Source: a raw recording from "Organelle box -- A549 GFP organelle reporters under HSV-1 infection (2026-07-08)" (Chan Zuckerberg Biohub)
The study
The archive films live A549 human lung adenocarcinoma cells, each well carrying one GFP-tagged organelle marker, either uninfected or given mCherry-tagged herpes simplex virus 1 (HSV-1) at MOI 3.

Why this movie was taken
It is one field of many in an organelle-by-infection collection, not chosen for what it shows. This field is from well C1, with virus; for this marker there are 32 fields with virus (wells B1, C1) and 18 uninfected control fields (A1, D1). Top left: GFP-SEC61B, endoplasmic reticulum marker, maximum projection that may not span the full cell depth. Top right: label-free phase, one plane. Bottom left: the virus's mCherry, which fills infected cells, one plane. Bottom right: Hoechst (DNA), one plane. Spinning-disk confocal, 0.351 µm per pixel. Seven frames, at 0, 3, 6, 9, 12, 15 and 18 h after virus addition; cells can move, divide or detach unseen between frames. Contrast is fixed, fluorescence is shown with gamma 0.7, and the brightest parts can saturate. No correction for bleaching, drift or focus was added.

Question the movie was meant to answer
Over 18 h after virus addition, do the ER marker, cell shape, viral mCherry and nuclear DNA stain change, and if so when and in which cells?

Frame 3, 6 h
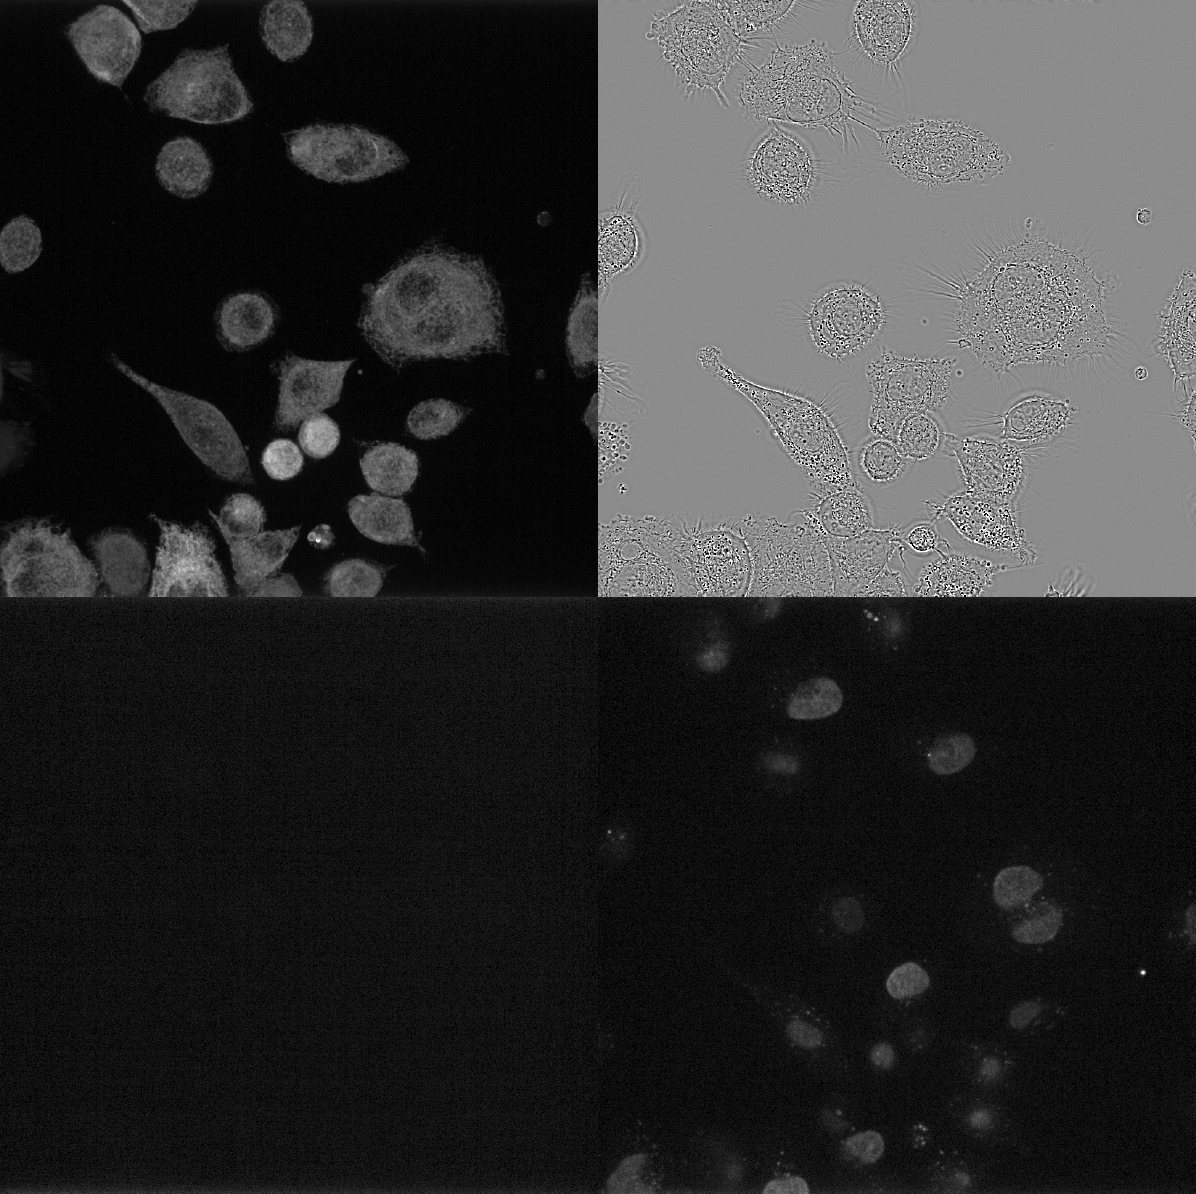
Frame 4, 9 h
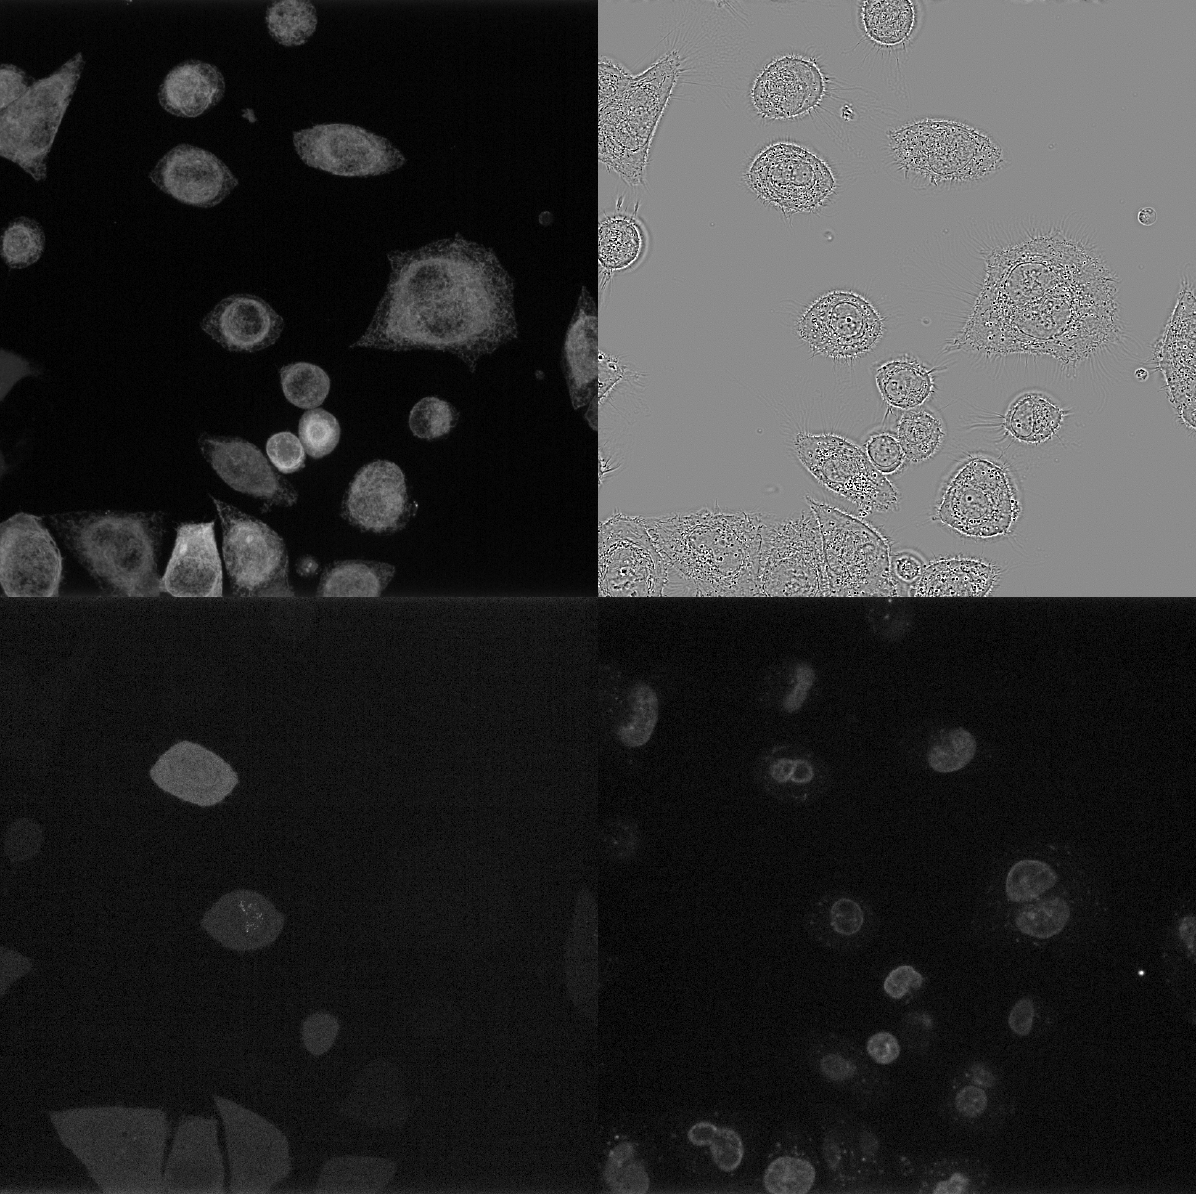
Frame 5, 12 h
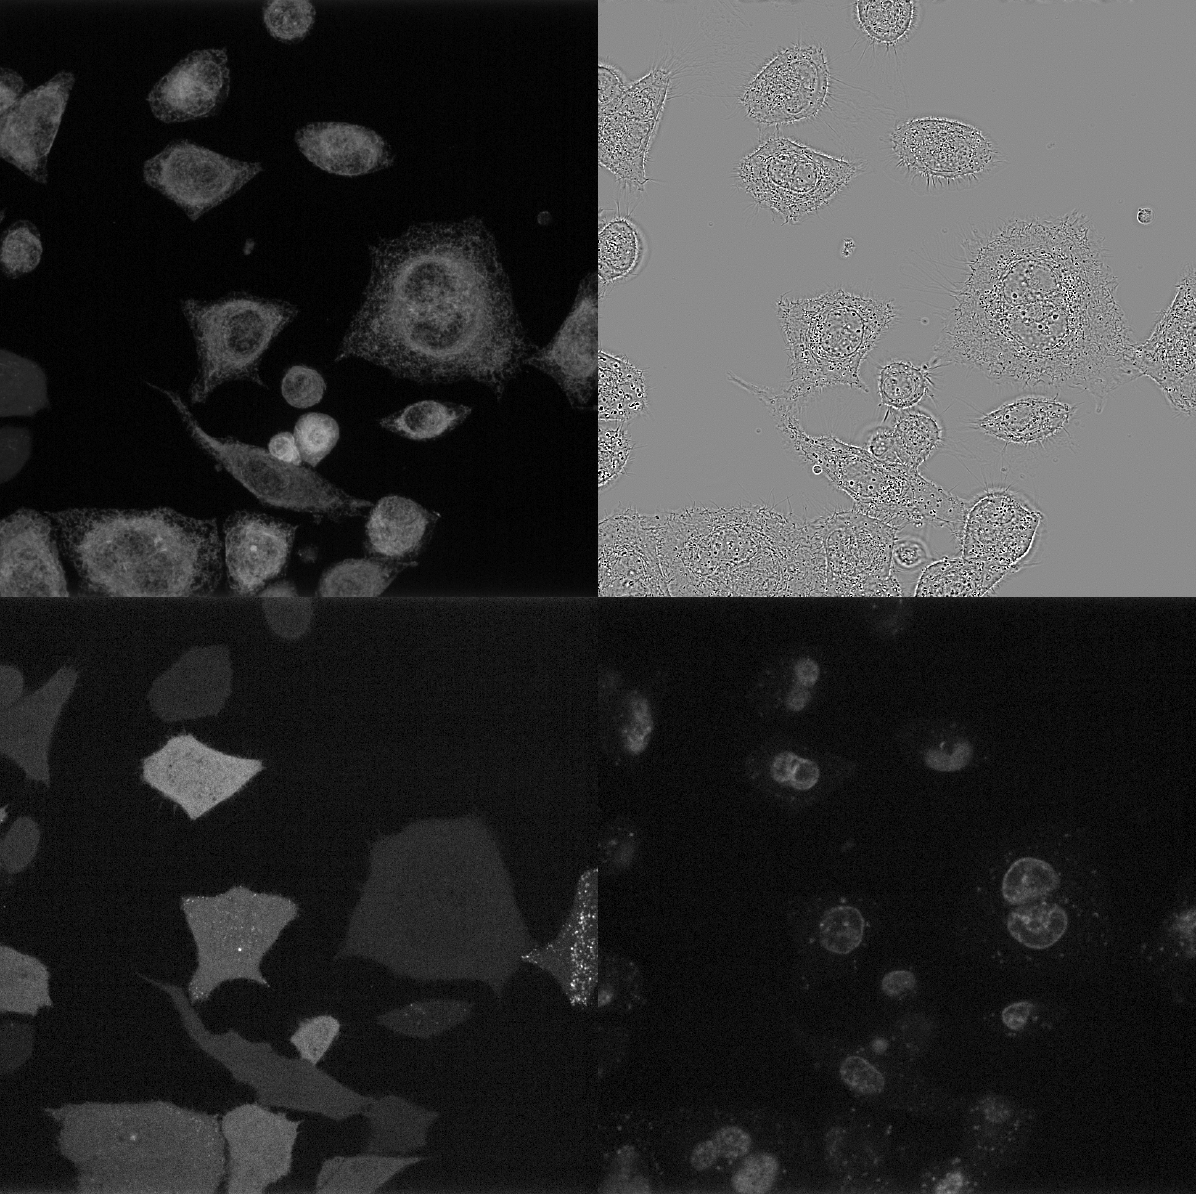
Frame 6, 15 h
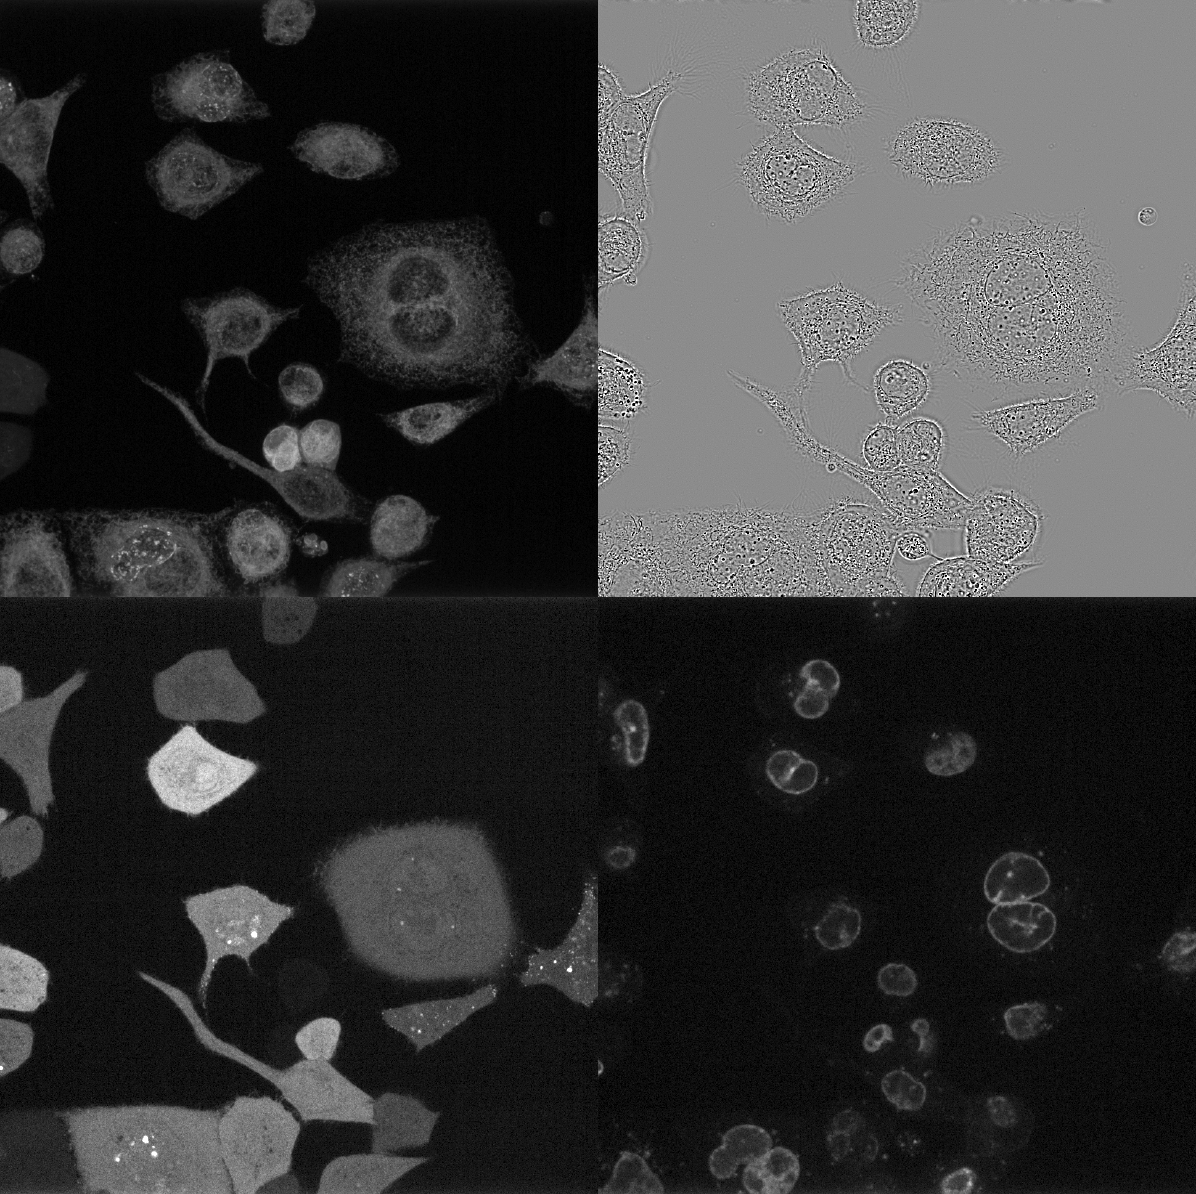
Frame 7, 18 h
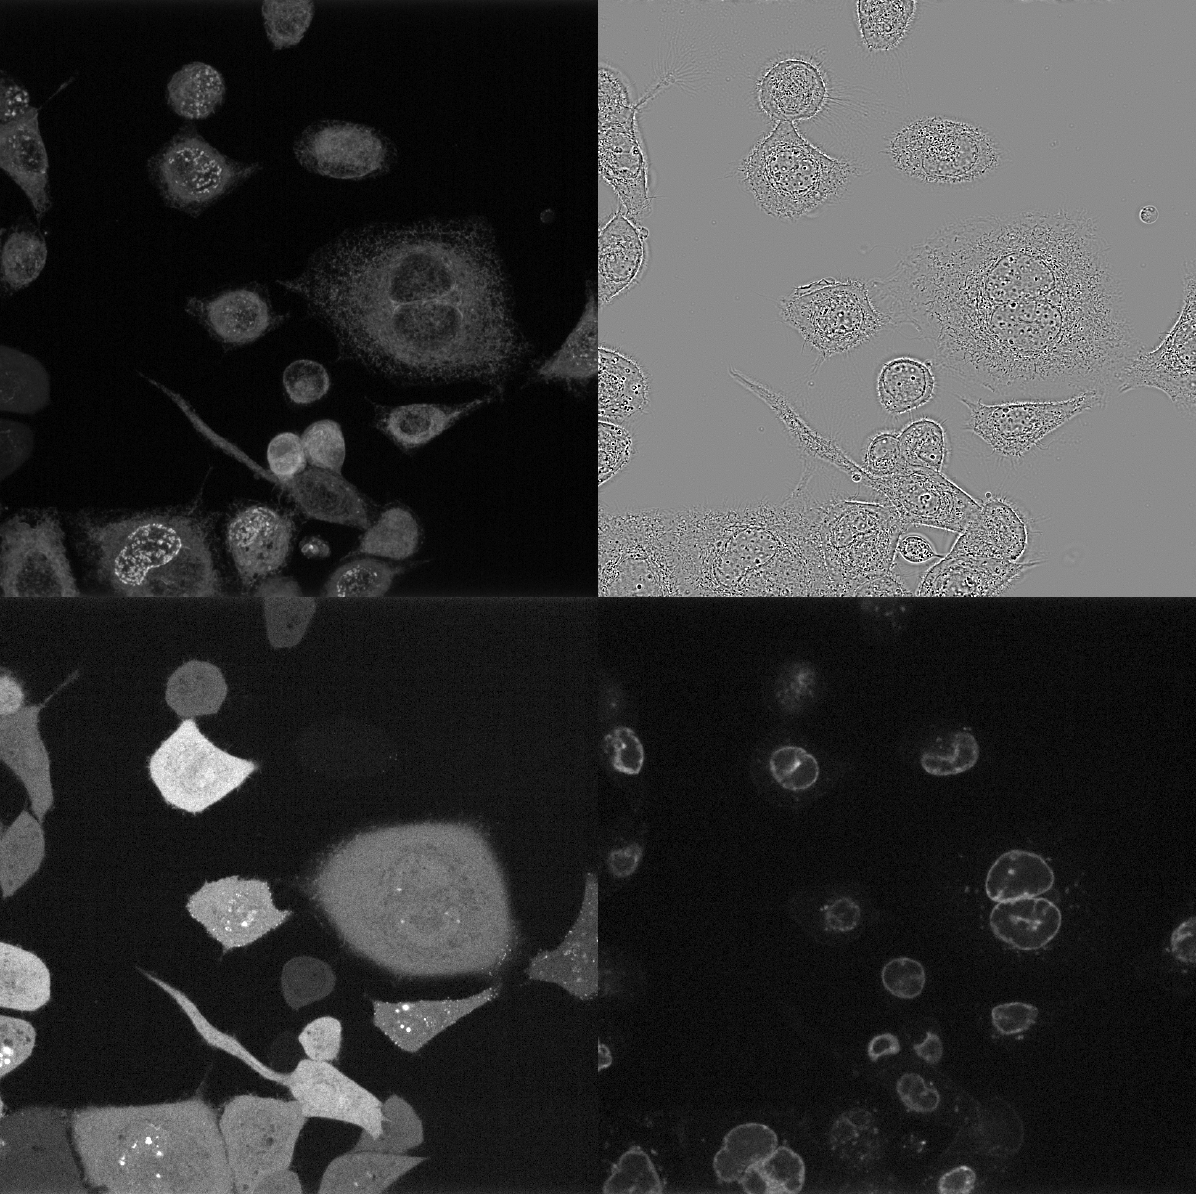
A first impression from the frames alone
Late SEC61B clusters follow chromatin margination with a long, cell-specific delay. Frames: the strongest expresser has a hollow nucleus by 9 h but only faint SEC61B spots at 15 h and clear ones at 18 h. The giant is hollow from 12 h and has none by 18 h. Chromatin displacement alone is therefore not sufficient. The spots do not coincide with the mCherry bodies. Inference: they mark a separate, later step of ER or nuclear-envelope remodelling, possibly linked to egress or to glycoprotein load at the translocon.

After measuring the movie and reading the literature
ER marker clusters on nuclei late in herpes infection
Late in herpes simplex infection, a marker of the cell's endoplasmic reticulum gathers into many bright clumps over the nucleus in at least 15 of 106 nuclei measured and in none of 85 uninfected ones, often after the cell's DNA has been pushed to the nuclear edge, although that order could not be settled in every cell.

HSV-1 replicates in the nucleus, displaces host chromatin to the edge, and must pass capsids through a nuclear envelope continuous with the ER. The first reader saw an ER marker cluster over nuclei late in infection and proposed a separate step after chromatin margination.

What cannot be tested first: no 3D position, second ER marker, untagged control, capsid label or late-gene block is available, so cause and mechanism are untested. The one predictive test that could be run did not support the order: of nuclei not yet spotted at 15 h, 7 of 34 hollow and 6 of 49 non-hollow gained spots by 18 h (p=0.36).

The spots themselves are real. In the main movie the fused cell rises from 5 to 27 to 44 spots at 12, 15 and 18 h and the strongest expresser from 0 to 6 to 25. All three other infected movies, from both wells, show them. A strict rule finds 21 of 106 infected and 0 of 85 control nuclei at 18 h; after review by eye 15 remain, in all four infected fields. They do not overlap mCherry bodies.

The order is partly supported. Among the 15, a raised Hoechst rim came earlier in 7, in the same 3 h frame in 4, and was unresolvable in 4; one tied cell shows faint spots before a hollow reading, in blurred Hoechst. Two independent late events could give the same pattern. The spotless giant is weak evidence that margination is insufficient, because it was hollow for only the last 3-6 h. Viral mCherry level does not predict spots.

Could the data processing make this? Maximum projection can lay ER above or below the nucleus over it, more so in rounded infected cells, and cannot place spots in the envelope. It does not easily explain dots along the rim of the spread fused cell. Gamma and fixed contrast are shared with controls. Three-hour sampling and single-plane Hoechst limit timing.

The best explanation is late remodelling of the nuclear envelope and attached ER into patches, which became a mesh in two nuclei. Aggregation of the tagged protein remains possible. The record reports none of this and has no paper. The nearest paper opened describes CHMP4B puncta at the rim, not associated with calnexin; ER compression around the envelope is also known, and its primary paper could not be opened. What is left as new is the clustering of SEC61B in live infection and its coarse timing. The archive's 3D stacks and a second ER marker would decide most of it.

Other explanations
1. Inner-nuclear-membrane invagination or proliferation with stalled primary virions (sub-case of the best explanation). For: late, nuclear, mesh in 2 nuclei. Against or missing: reported mainly with Us3 loss or host-factor depletion; no EM or capsid label. About 30%.
2. ER packed against the nucleus, seen in projection (overlaps the best explanation). For: HSV-1 compresses ER around the envelope; infected cells round up, and the maximum projection stacks ER above and below the nucleus; cytoplasm beside strict nuclei also has more maxima than in controls (3.1 against 1.0 per 1000 px; the nearby ring can include neighbouring spots). Against: discrete dots also in spread cells and along the fused nucleus's rim. About 25%.
3. Aggregation of tagged SEC61B, or stress or dying cells. For: 1 of 21 strict hits is a dead-looking nucleus; very dim GFP cells with hollow nuclei show no spots, possibly only lack of label; rare blobs in controls. Against: spread cells with intact ER network have them. About 25%.
4. mCherry bleed-through, focus or display. Against: no overlap, same fixed contrast, absent in controls. Under 3%.
5. Amount of viral mCherry. Does not predict loose positivity at 18 h (p=0.35); one convincing nucleus has mCherry 0.05 against a control maximum of 0.034. This is not a measure of viral dose.

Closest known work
Nearest opened: PMC6107581: CHMP4B puncta at the nuclear rim in HSV-1 infection, with UL31/UL34 and lamin but not with the ER protein calnexin; CHMP4 depletion gives aberrant nuclear puncta and inner-membrane invaginations. Left as new: an ER translocon-associated marker forming clusters over the nucleus in live, unperturbed infection, and its coarse timing.
PMC8146395 (opened) and PMC9262197 (opened) report that HSV-1 compresses or condenses ER around the nuclear envelope and that UL34 loss disperses it, citing Maeda et al. 2017 (PMC5446647; tried, not openable). That paper may already show this pattern.
PMC6406291 (opened): ER protein VAPB enriched at the rim (NE:ER 1.18 to 1.80 by 16 h), not described as clusters.
PMC6681629 (opened): nuclear-membrane folds by EM in Us3 mutants.
PMC8673650 (opened): margination first, greater capsid access to chromatin by 12 h; no ER marker in the passages read.
PMC7948757 (opened for search terms only): staged reporter virus; no passage on Sec61 or nuclear rim matched.
PMC6080407 (opened): nuclear, ER and Golgi membrane continuity by EM.
PMC8412291 (opened for search terms, no match).

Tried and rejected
Two early spot thresholds were too permissive: the first called over half of control nuclei positive, the second stayed noisy. The looser final rule admits the giant. Even the strict rule has 6 of 21 hits that I reject by eye, without blinding. The rim/centre ratio fails on folded nuclei with a bright seam (strongest expresser 0.45 at 9 h though two rings are visible) and on blurred frames.
Against the order: hollowness at 18 h does not predict loose positivity (22/53 hollow against 18/53, p=0.55); hollowness at 15 h does not significantly predict new strict spots (7/34 against 6/49, p=0.36). Both include false-positive calls. Bleed-through rejected. My earlier statement that no cell argued against the order is withdrawn because of other3 (165,137).

